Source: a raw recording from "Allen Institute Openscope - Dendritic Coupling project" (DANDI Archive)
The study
Awake, head-fixed mice free to run on a wheel watch Gabor sequences or natural movies, first habitual, later with violated patterns. Two depths of a visual cortical area are imaged together to ask whether coupling between apical dendrites and cell bodies depends on how well visual input matches predictions.

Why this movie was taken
It is one of many recordings, not selected for its content, and may be uneventful. Female mouse 655580 (Rbp4-Cre;Camk2a-tTA;Ai93, 106 days), primary visual cortex; GCaMP6f in layer 5 pyramidal neurons brightens as calcium rises with activity. Left: 18 µm nominal depth, aimed at apical dendrites. Right: 355 µm, aimed at cell bodies. A bright cell may ghost at the same spot in the other panel. Forward movies: 'Touch of Evil' 0.7-9.7 and 10.7-19.7 s, 'worms' 20.7-29.7 s, 'flower' 30.7-39.7 s, 'Touch of Evil' 40.7-49.8 s; about 1 s blank between. Logged running speed is 0 throughout. Two-photon, 9.5 Hz, motion-corrected and denoised, 3 raw frames averaged per frame (about 0.32 s); 160 frames, 0-50.12 s. Fixed contrast set separately per panel, gamma 0.7; scale not recorded; orientation may be rotated or mirrored.

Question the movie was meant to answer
Does fluorescence change in either plane during habitual movies, where and when, and are any changes related between planes or to movie timing?

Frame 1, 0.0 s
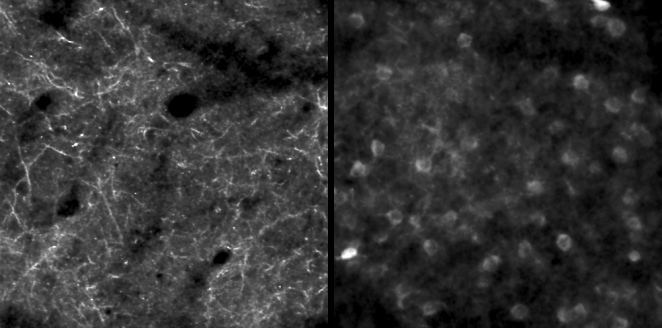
Layer 5 pyramidal neurons span the depth of visual cortex: their basal dendrites and cell bodies collect largely local and feedforward input, while their apical tufts near the surface receive much of the feedback from higher areas. Other work shows that a long trunk links the two compartments, carrying back-propagating action potentials upward and dendritic calcium spikes downward. GCaMP6f reports the calcium that enters with either, so the experiment can ask whether tuft and soma activity rise together as familiar movies play.

In the shallow plane, thin, branching processes and small bright spots, probably tuft branches and spines or varicosities, fill the neuropil around dark, unlabelled blood vessels. In the deep plane, many somata appear as dim rings because GCaMP is largely excluded from the nucleus. A broad dark band crosses matching regions of both planes, probably where a surface vessel absorbs and scatters light.

The mouse is stationary and the first movie has not begun, so this is a pre-stimulus state. Most somata are dim, consistent with little recent spiking. Two much brighter cells at the margins look filled through the nucleus; they may be active, but strong expression or poor health could give the same look. One frame cannot separate resting brightness from activity, nor show which branches belong to which somata.

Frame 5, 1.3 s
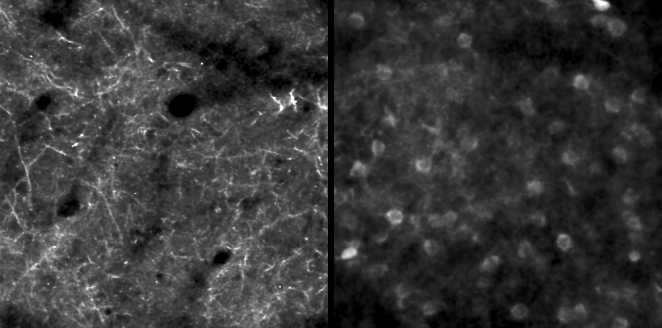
The first movie begins in this interval, and a few tuft branches and somata show calcium rises while most of the population stays near its resting level. In the shallow plane, a branch at the margin brightens first, around movie onset, and is fading by 1.3 s. Two short neighbouring segments, dim until then, light up together within one 0.3 s frame. Their jagged outlines suggest spiny dendrite, and their simultaneous rise fits one tuft crossing the focal plane twice. A back-propagating spike burst or a dendritic calcium spike could fill them this way; a local dendritic spike is also possible.

In the deep plane, one ring-shaped soma brightens at 1.3 s, as does a smaller star-shaped profile, probably a cell edge or dendrite. The soma lies far laterally from the active segments, so shared timing does not show they belong to one neuron. One onset also cannot separate a visual response from spontaneous firing.

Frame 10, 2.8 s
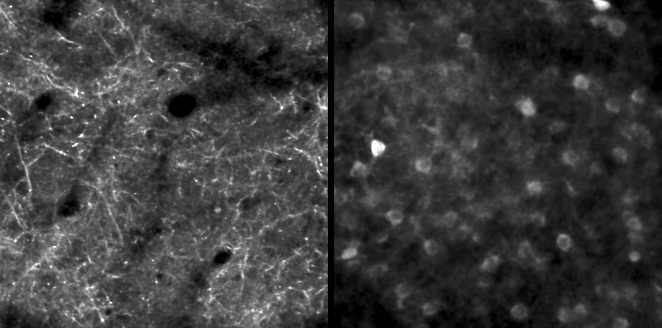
Layer 5 neurons are firing in staggered, separate episodes during the first film, until a broad rise begins at 2.8 s. In the shallow plane, the paired tuft segments peak around 1.6 s, keep about 40% of that rise at 2.2 s and are near rest by 2.5 s. Another branch, well away from them, flashes at 1.6-1.9 s. Such brief, branch-wide transients fit a short spike burst or dendritic spike followed by calcium clearance.

The deep cells follow different courses. The earlier ring-shaped soma fades after 1.6 s, and a blurred profile nearby, probably a slightly out-of-focus soma, peaks at 1.9 s and fades. A tapered soma instead climbs from about 1.6 s to a bright plateau at 2.8 s, and a more distant soma stays raised. Because GCaMP6f decays within a fraction of a second to about a second, the climb probably reflects continued or accelerating spiking.

By 2.8 s the neuropil and many scattered puncta brighten across the whole tuft plane in one 0.3 s step, and the deep plane rises more weakly. Many unresolved processes probably became active together, through shared visual or arousal input. Whether the film drives this needs repeats.

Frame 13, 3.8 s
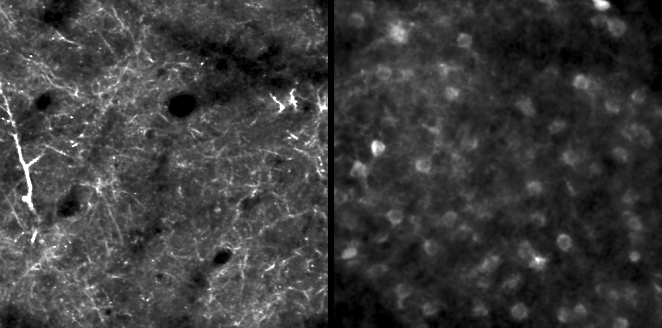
A large calcium event fills one apical dendrite at the tissue margin on top of the broadest rise so far. The tuft-plane neuropil peaks near 3.2 s and the deep plane near 3.5 s. Nearly all areas rise, by different amounts and at different times in the two planes, so shared population activity, visual or arousal-related, is more likely than a brightness artefact.

The dendrite's main shaft, side branch and a short detached segment further along, probably the same dendrite re-entering the plane, are dim at 3.2 s, bright together at 3.5 s and still bright at 3.8 s. They far outshine the raised neuropil, so this is probably one neuron. The spread suggests a dendritic calcium spike or back-propagating burst, but 0.3 s sampling hides where it began. The earlier jagged pair lights up again by 3.8 s.

In the deep plane the tapered soma quietens after 3.5 s. A distant soma brightens from 3.2 s and another by 3.8 s. A blurred, probably out-of-focus profile rises at 3.5 s and peaks at 3.8 s, just as the dendrite does. It is the best-timed candidate partner, but it is not directly beneath the dendrite and many cells are active in this window. One very bright marginal cell has dimmed since the start, so activity contributed to its earlier brightness.

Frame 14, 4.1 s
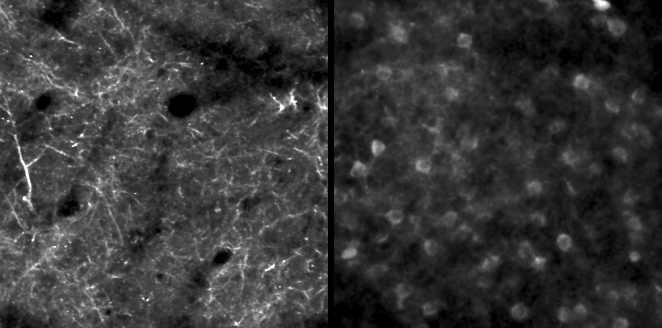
Both the large dendritic calcium event and the broad population rise are now ending. Between 3.8 and 4.1 s, calcium falls along the whole active dendrite, but the detached segment and the upper stretch return almost to rest, while the central shaft and a bulbous side stub stay bright. Thin processes generally clear calcium faster because they have more membrane for their volume, but these ends may also have started with less calcium, and display saturation may hide part of the shaft's decline. Fading from the ends therefore does not show where the event began. The distant jagged pair also dims, so its second transient was brief.

In the deep plane, the blurred profile that rose with the dendrite and the distant soma each lose about half their excess signal over the same interval. The neuropil falls too in both planes, so the decline is not confined to the brightest structures. This fits a population-wide lull after shared activity, followed by calcium clearance and GCaMP6f decay. It happens mid-film, so no blank screen caused it. Because so much is falling together, shared decay does little to pair the dendrite with either cell.

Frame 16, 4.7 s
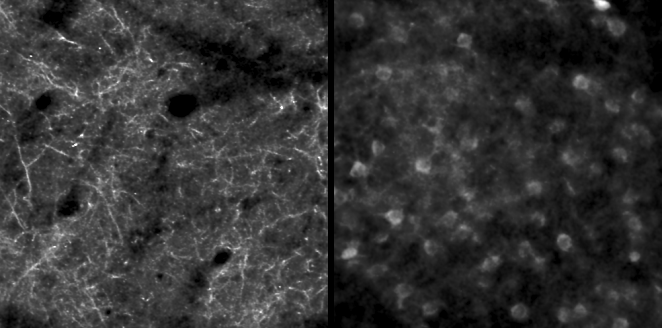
The large apical calcium event has now largely run its course. The shaft, side branch and bulbous stub lose most of their excess calcium between 4.1 and 4.4 s, then change more slowly to a faint outline by 4.7 s. This slowing decline fits extrusion and buffering with no new spike; GCaMP6f unbinding also shapes it. A nearby oblique segment stays steady throughout, so its brightness is probably resting expression. The distant jagged pair also falls back.

In the deep plane, several recently bright somata fade, but another soma, dim at 4.1 and 4.4 s, brightens by 4.7 s, probably after a short burst of spikes. It starts about a second after the dendritic event, far too late for back-propagation or a directly triggered somatic burst, which take milliseconds. No comparably clear tuft onset accompanies it. Activity is therefore still passing between different cells mid-film, with no visible coupling between planes here.

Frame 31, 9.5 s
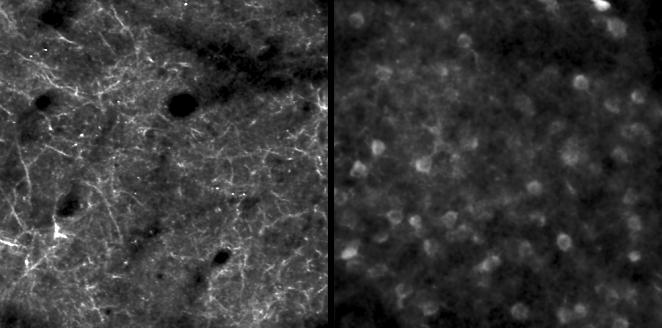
Layer 5 activity stays sparse and passes between cells until late in the film, when a recurring-looking group of cells and then a tuft become active. The soma bright at 4.7 s has faded by 5.7 s, and a marginal soma brightens around 6.3 s and is dim again by 7.9 s. A small, compact soma rises from 7.9 s to a peak at 8.5 s and is mostly faded by 9.5 s. A second compact soma, well away from it, peaks just before it at 8.2 s. Their stable neighbours argue against a focus shift.

With these two cells, isolated puncta flash across the tuft plane at 8.2-8.5 s, and fine dots appear in the deep plane. The puncta are far apart with no lit shaft between them, so they are probably axonal boutons, from these or other co-active layer 5 cells, or less likely spines. The two planes therefore share this episode, which could reflect common input or one axonal arbor.

At 9.5 s, large calcium rises appear in a thick branch point and nearby segments at the tuft-plane margin, probably parts of one apical tuft. A deep soma starts to brighten then, laterally well away. The film ends at about 9.7 s, so this is not clearly an offset response.

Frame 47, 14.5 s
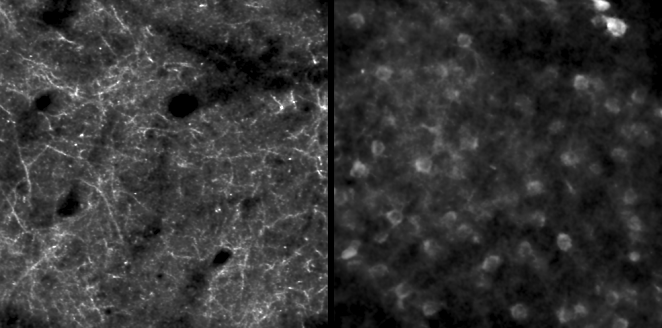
As the same film restarts, several of the cells and branches active early in the first showing fire again at nearly the same moments. The tuft event at the end of the first film first dies away within about a second, across the blank. The jagged dendritic pair then peaks at 11.7 and 13.9 s, 1.0 and 3.2 s into the film; in the first showing it peaked at 0.9-1.0 and 3.1 s. A star-shaped deep profile and a blurred soma repeat to within about 0.1 s, the tapered soma fires again but somewhat earlier, and another soma peaks with the pair's second flare in both showings. This agreement across planes favours film-locked drive, although two showings cannot exclude chance.

Not everything repeats. The large dendritic event of 3.5 s has no counterpart, and other tuft segments brighten at 12.0 s. At 12.6 s a branch flares near the vessel beside the late-film tuft, but its shape differs, so it may belong to another cell.

The tapered soma keeps fading through the pair's second flare, and the star-shaped profile was silent at the pair's 3.8 s flare, so neither follows the pair faithfully. A marginal soma flares at 14.2 s; a short tuft segment flashes in the same frame, but far away laterally.

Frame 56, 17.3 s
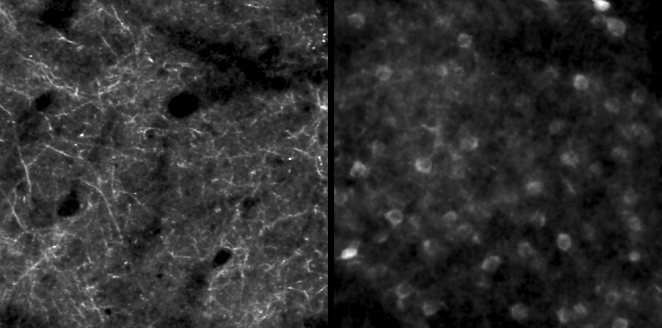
Layer 5 activity continues to pass between individual neurons midway through the second film. The jagged dendritic pair and the marginal soma lose most of their calcium signal by about 15.4 s. A ring-shaped soma flares at 14.8-15.1 s, then falls sharply by 15.4 s and more slowly afterwards, fitting a short spike burst followed by clearance. Its nucleus stays dark because the sensor remains largely in the cytoplasm. One of the two very bright marginal cells seen at the start is near rest at 15.8 s, reaches display saturation by 16.4 s and is still decaying at 17.3 s. Its brightness at the start was therefore at least partly activity.

A short tuft segment flashes at 14.5-15.1 s, laterally distant from the ring-shaped soma, so overlapping in time cannot pair them. The bright marginal cell's event has no clear tuft partner, although a few marginal puncta, perhaps spines or axonal varicosities, appear by 17.0 s. It peaks about 5.7 s into the film. The marginal soma active at that point in the first showing was a different cell, so this is not a repeat.

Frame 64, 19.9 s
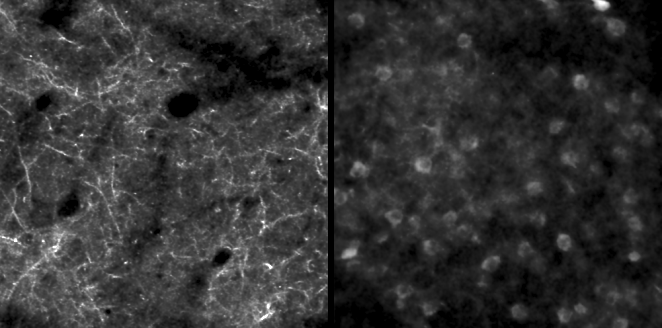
Layer 5 neurons keep taking turns firing as the second film ends, then tuft calcium rises at two margins. A ring-shaped soma flares at 17.7 s and is nearly at rest by 18.3 s, fitting a short spike burst. Another soma is bright at 18.0-18.3 s and has mostly faded by 18.6 s. Two neighbouring tuft segments flash with it, peaking at 18.0 s, but they lie far away laterally, so this is a coincidence in time only. A third soma climbs to a peak near 19.5 s.

The compact cell seen late in the first showing is active again at 18.3-18.6 s, about 7.6-7.9 s into the film, but more weakly and without its earlier scattered puncta. Film content could drive it, and so could time since film onset.

Tuft segments at one margin brighten by 19.5 s, before the film stops, so offset cannot have triggered them. The same branches lit up at 12.0 s, only 1.3 s into this film, so they are not tied to one film moment. A separate marginal group lights up at 19.9 s, too near the blank's start to assign. Taken over the whole film, activity in both planes resembles the first showing best when the two are aligned in film time, mostly because of the early events.

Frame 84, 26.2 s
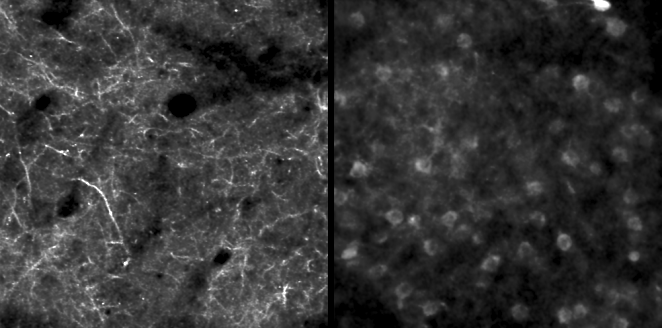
Two separate dendritic calcium events break an otherwise quiet "worms" film. About 1 s in, a long straight segment, a branched segment and a bright spot are faint at 21.4 s, flare together at 21.8 s and have mostly faded by 22.1 s, fitting a brief burst or dendritic spike in one tuft or several co-driven ones. One soma at the deep plane's margin brightens in the same frame, but far away laterally.

Then, about 5 s in, a larger event fills one apical dendrite. Its long curved shaft, short side branch and a bulbous spot beyond its end, probably the same dendrite re-entering the plane, are at rest at 25.5 s, bright together at 25.8 s and only slightly dimmer at 26.2 s. A nearby resting-bright process does not join, so a back-propagating burst or dendritic calcium spike in one neuron is likely.

In the deep plane, a marginal soma flashes at 20.5-20.8 s, too close to film onset to assign. A ring-shaped soma is bright at 24.3-24.6 s and has faded by 25.5 s. At 25.8-26.2 s the compact cell brightens weakly; it lies laterally near the dendrite. That cell was much brighter at 8.5 s with this dendrite at rest. In V1 about 40% of somatic events fade before the distal tuft (PMC6974354), so this does not exclude a pairing, but nothing here establishes it.

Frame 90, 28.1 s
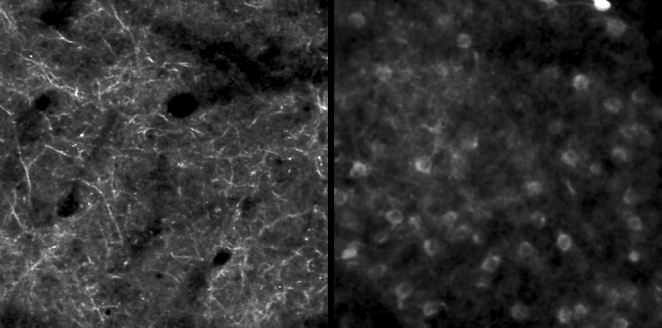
Calcium in the large apical dendrite collapses after about 0.6 s, while other structures reach later peaks. The shaft and side branch, bright at 25.8 and 26.2 s, lose most of their excess by 26.5 s, then fade slowly to a resting outline. This fits a brief spike burst or dendritic spike with no sustained firing behind it, and GCaMP6f unbinding may account for much of the visible decay. The shaft falls along its whole length, giving no clue to where it fired. A jagged tuft segment far away peaks at 26.5 s and is nearly dark by 27.1 s, and another short segment flashes at 26.8 s, so these are probably separate neurons.

In the deep plane, the compact candidate cell also fades, but more gradually, and another soma that was bright at 26.2 s fades too, so the pairing gains little support. A different soma rises at 26.5 s, peaks near 26.8 s and is dim by 28.1 s. The short tuft segment peaks with it, but far away laterally. Activity then quiets in both planes about 7 s into "worms", with the film still playing, so offset did not cause the lull.

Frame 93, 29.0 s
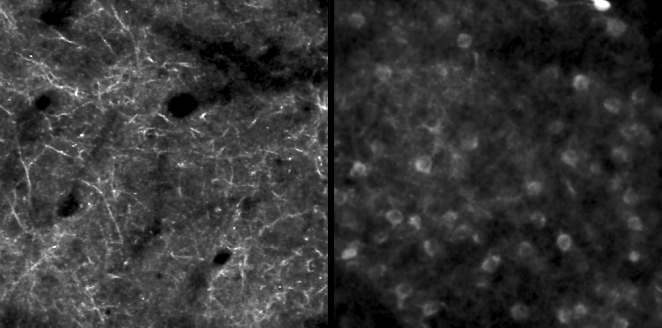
The lull in layer 5 ends about 8 s into "worms" with a brief calcium event in part of the tuft layer. Several short, separated segments beside and below a round blood vessel sit at rest through 28.4 s, flash together at 28.7 s and have mostly faded by 29.0 s; one beside the vessel keeps some of its signal. Neighbouring processes and the vessel outline stay steady, so a focus shift is unlikely. The simultaneous rise suggests branches of one tuft crossing this thin plane, filled by a back-propagating burst or dendritic spike, although cells sharing input could look the same. The quick collapse fits a very short event in thin branches that clear calcium fast.

In the deep plane, two small somata brighten with it. One rises in the same 28.7 s frame and is half faded at 29.0 s; its timing fits, but it lies laterally away and no trunk links them. The other is the compact cell, already rising at 28.4 s. It was also active 7.6-8 s into both "Touch of Evil" showings, so its late-film firing is not specific to that film's images. Time since film onset, a slow internal rhythm or chance remain possible. Most other somata barely change.

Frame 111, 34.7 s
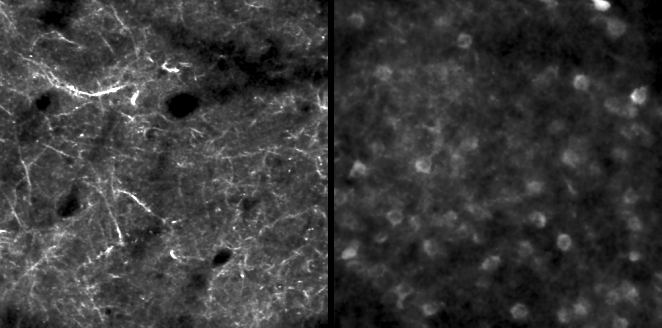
Layer 5 tufts break a quiet spell with the broadest set of branches to light up in this stretch, about 4 s into "flower". A long curved branch, an oblique branch below it, the far end of a neighbouring process and several short, thick segments stay near rest at 33.7 s but are bright by 34.7 s. Vessel outlines and many nearby processes barely change, so a focus shift is unlikely. These pieces could be one widely branching tuft filled by a burst or dendritic spike, or several neurons sharing feedback or an arousal signal; logged running stays at zero.

One marginal soma is already bright at 34.4 s, a frame before most of these branches, and peaks with them at 34.7 s. It lies far laterally and most somata do not follow, so the tuft event has no identified somatic source.

Earlier, a row of puncta, probably boutons along one axon, lights up by 30.3 s, before the film begins, so film onset did not trigger it. A short segment brightens at 30.9 s, too close to onset to assign. A thin process with neighbouring segments and a separate soma then flare by 31.8 s and are near rest by 32.8 s. The film's start therefore brings only sparse activity, not a population-wide response.

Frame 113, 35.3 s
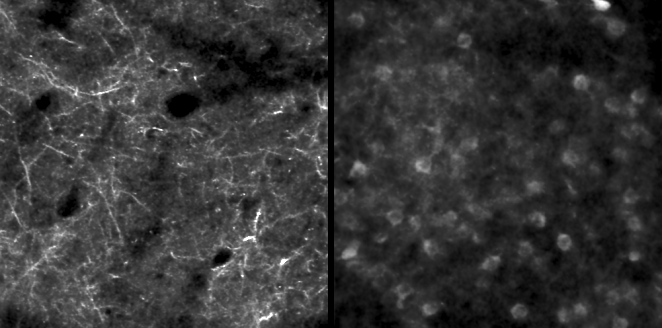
The broad tuft event ends within about 0.6 s, and a second group of dendrites becomes active as it fades. The long curved branch, oblique branch, process end and thick segments all dim somewhat by 35.0 s and are close to rest by 35.3 s. This parallel decline strengthens the case for one shared event, whether in one tuft or several co-driven neurons, with little further calcium entry.

Near the small vessel, jagged segments begin to brighten at 35.0 s and are strong by 35.3 s, along with pieces further toward the margin. Their opposite time course suggests a different neuron. They are not the jagged pair that flared during "Touch of Evil": that pair lies elsewhere beside the large dark vessel and stays at rest here, so this movie does not show it responding to "flower".

The marginal soma drops sharply by 35.0 s, before most of the first tuft's signal is lost. Somata usually clear calcium more slowly than thin branches, so this weakens that pairing. Another soma brightens modestly at 35.0 s but fades as the jagged segments grow, leaving them without a clear somatic partner.

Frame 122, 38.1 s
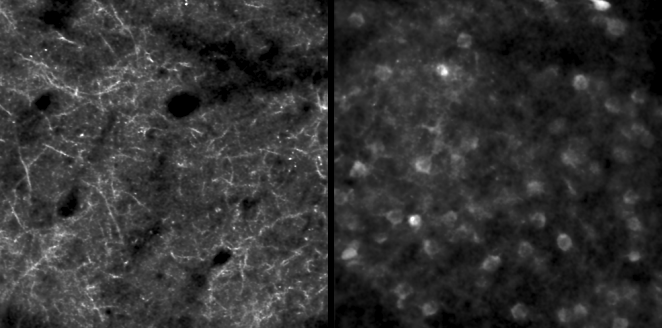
Layer 5 tufts fall quiet after the jagged dendrites' transient, and late in "flower" two somata fire together as they did late in the first "Touch of Evil". The jagged segments lose nearly all their excess calcium between 35.3 and 35.9 s, fitting a brief burst or dendritic spike without continued firing. Apart from a short marginal segment that flares again around 37.2 s and soon fades, the tuft stays near rest. In the deep plane, a few marginal profiles brighten weakly near 35.9 s, several scattered somata near 36.6-37.2 s, and one marginal soma flares at 37.5 s.

The compact soma rises from 37.5 s and keeps brightening to 38.1 s. A second, distant soma shows only a faint rise at 37.8 s before becoming bright at 38.1 s. Their neighbours stay steady, so these are probably spike bursts rather than a focus shift. The same two cells were bright at 8.2-8.5 s, about 7.7 s into a different film, so shared input or a common network episode is more likely than a one-off coincidence, and the images themselves are not the obvious cause.

Scattered puncta begin to brighten in the tuft plane, but no extended branch does. The film is still running, so offset did not trigger them.

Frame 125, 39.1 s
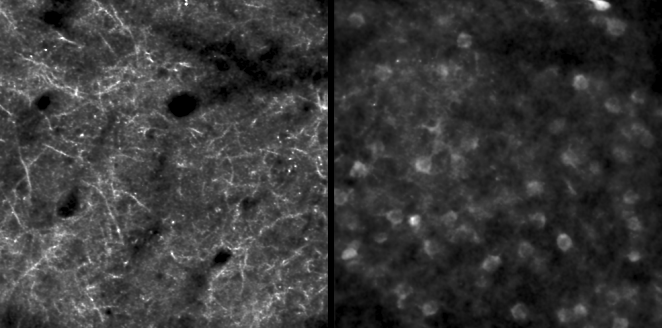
The late-"flower" episode spans both planes and repeats, in detail, the one seen late in the first "Touch of Evil". The upper cell peaks at 38.1 s and has lost about three quarters of its rise by 39.1 s. The compact cell brightens further to 38.5 s, stays bright at 38.8 s and is partly faded at 39.1 s, so it probably kept spiking longer. At 8.2-8.5 s the two cells fired in the same order, a frame apart.

In the shallow plane, scattered puncta strengthen at 38.5-38.8 s and persist as the somata fade. Many lie at the same sites as the puncta of 8.2-8.5 s, and fine dots in the deep plane recur too. They show no matching spot in the other plane, so crosstalk does not explain them. Isolated dots far apart, returning together with no lit branch between them, fit boutons on axons of these or other co-active layer 5 cells better than one neuron's tuft. Two occurrences make shared drive or a common source likely, but they do not identify it.

Neuropil in the tuft plane also starts to brighten from 38.8 s. Both cells decline before the film ends at about 39.7 s, so offset did not cause it.

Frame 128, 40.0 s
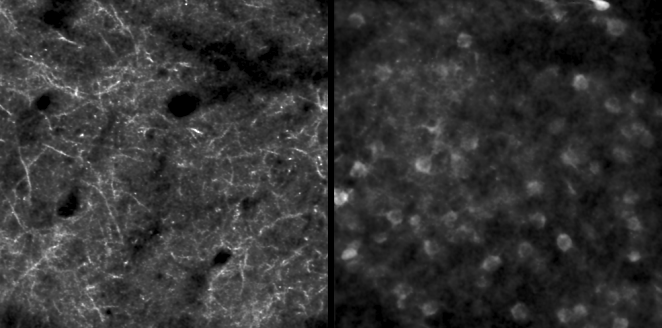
A broad neuropil rise and one very brief apical calcium event come just before "flower" ends. The tuft-plane neuropil, climbing since 38.8 s, peaks at 39.4 s with a smaller rise in the deep plane, and is back near rest by 40.0 s. It starts before the film stops, so offset did not trigger it.

A jagged, probably spiny branch at the margin of the shallow plane and a short detached segment nearby are at rest at 39.1 s, flare together at 39.4 s, lose much of their signal by 39.7 s and are near baseline by 40.0 s. This fits a short back-propagating burst or dendritic spike in one neuron. No soma clearly rises with it; a branched deep profile, probably a dendrite, brightens modestly in the same frame. The compact soma falls close to rest, and the marginal puncta dim, so both earlier episodes are ending.

Across the film's end, a marginal soma begins to brighten by 39.7 s and is strong at 40.0 s, probably through a spike burst. A short dendritic segment beside the large vessel lights up at 40.0 s. They lie far apart laterally, so they need not belong to one neuron. The soma's onset straddles the switch to blank too closely to assign, and most of the population does not respond.

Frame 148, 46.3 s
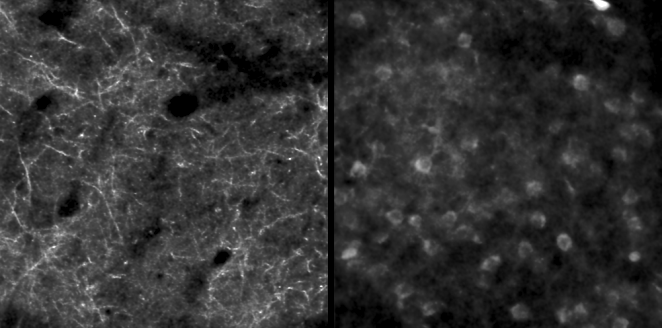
Layer 5 activity stays sparse as "Touch of Evil" starts a third time, and the early sequence shared by the first two showings does not return. The jagged pair, the star-shaped profile, the tapered soma and the soma that had joined the pair's second flare all stay near rest. Film content alone therefore does not explain those responses; closely spaced repetition, adaptation or a change in brain state may matter.

The marginal soma and the dendritic segment beside the large vessel are near rest by 41.0 s. A marginal tuft branch, the one that flashed near the first film's onset, and a short segment elsewhere are bright at 41.6-41.9 s. A few puncta brighten by 42.2 s, a soma peaks near 43.5 s, and the very bright marginal cell flares at 42.2-42.9 s; a bright streak at its position in the shallow plane is probably its ghost.

Two jagged segments near one margin flare at 44.1 s, partly fade by 44.4 s and are gone by 45.4 s. They are not the earlier pair, which lies elsewhere. A lower soma is raised at 43.8-44.1 s, but far laterally. At 45.4-45.7 s another branch, which had brightened near the start of "flower", flares with short segments elsewhere, without a clear somatic partner. All are quiet by 46.3 s.

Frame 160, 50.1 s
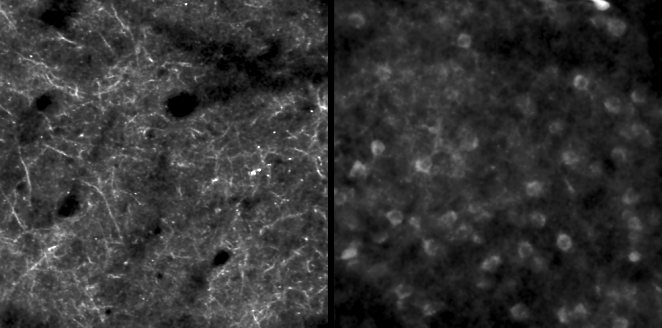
The compact soma fires late in the film once more. It is faintly raised at 46.7-47.3 s, bright by 47.6 s, brightest at 47.9-48.2 s and largely faded by 49.5 s, which fits a spike burst followed by clearance. This peak is about 7.2 s into "Touch of Evil". The cell was active 7-8 s into every film so far, including "worms" and "flower", so its timing follows time since film onset, or a slow rhythm of similar period, better than one film's images. It also fired weakly 5 s into "worms", and the films came about every 10 s, so these explanations cannot be separated.

Two other somata peak at 47.0-47.3 s, just before it; both had also brightened about 6.5 s into "flower". The second compact cell and most of its associated puncta stay quiet this time, so that larger group does not always fire together.

A few tuft puncta flash at 47.6 s, but no extended branch follows the soma. A short marginal branch flares at 49.5-49.8 s and fades by 50.1 s. The tapered soma climbs from about 48.9 s to near 49.8 s, starting before film offset. A cluster of puncta, probably spines or axonal varicosities and partly at the sites of 47.6-47.9 s, becomes intense only by 50.1 s, too close to offset to assign. Neither plane gives a confirmed partner.

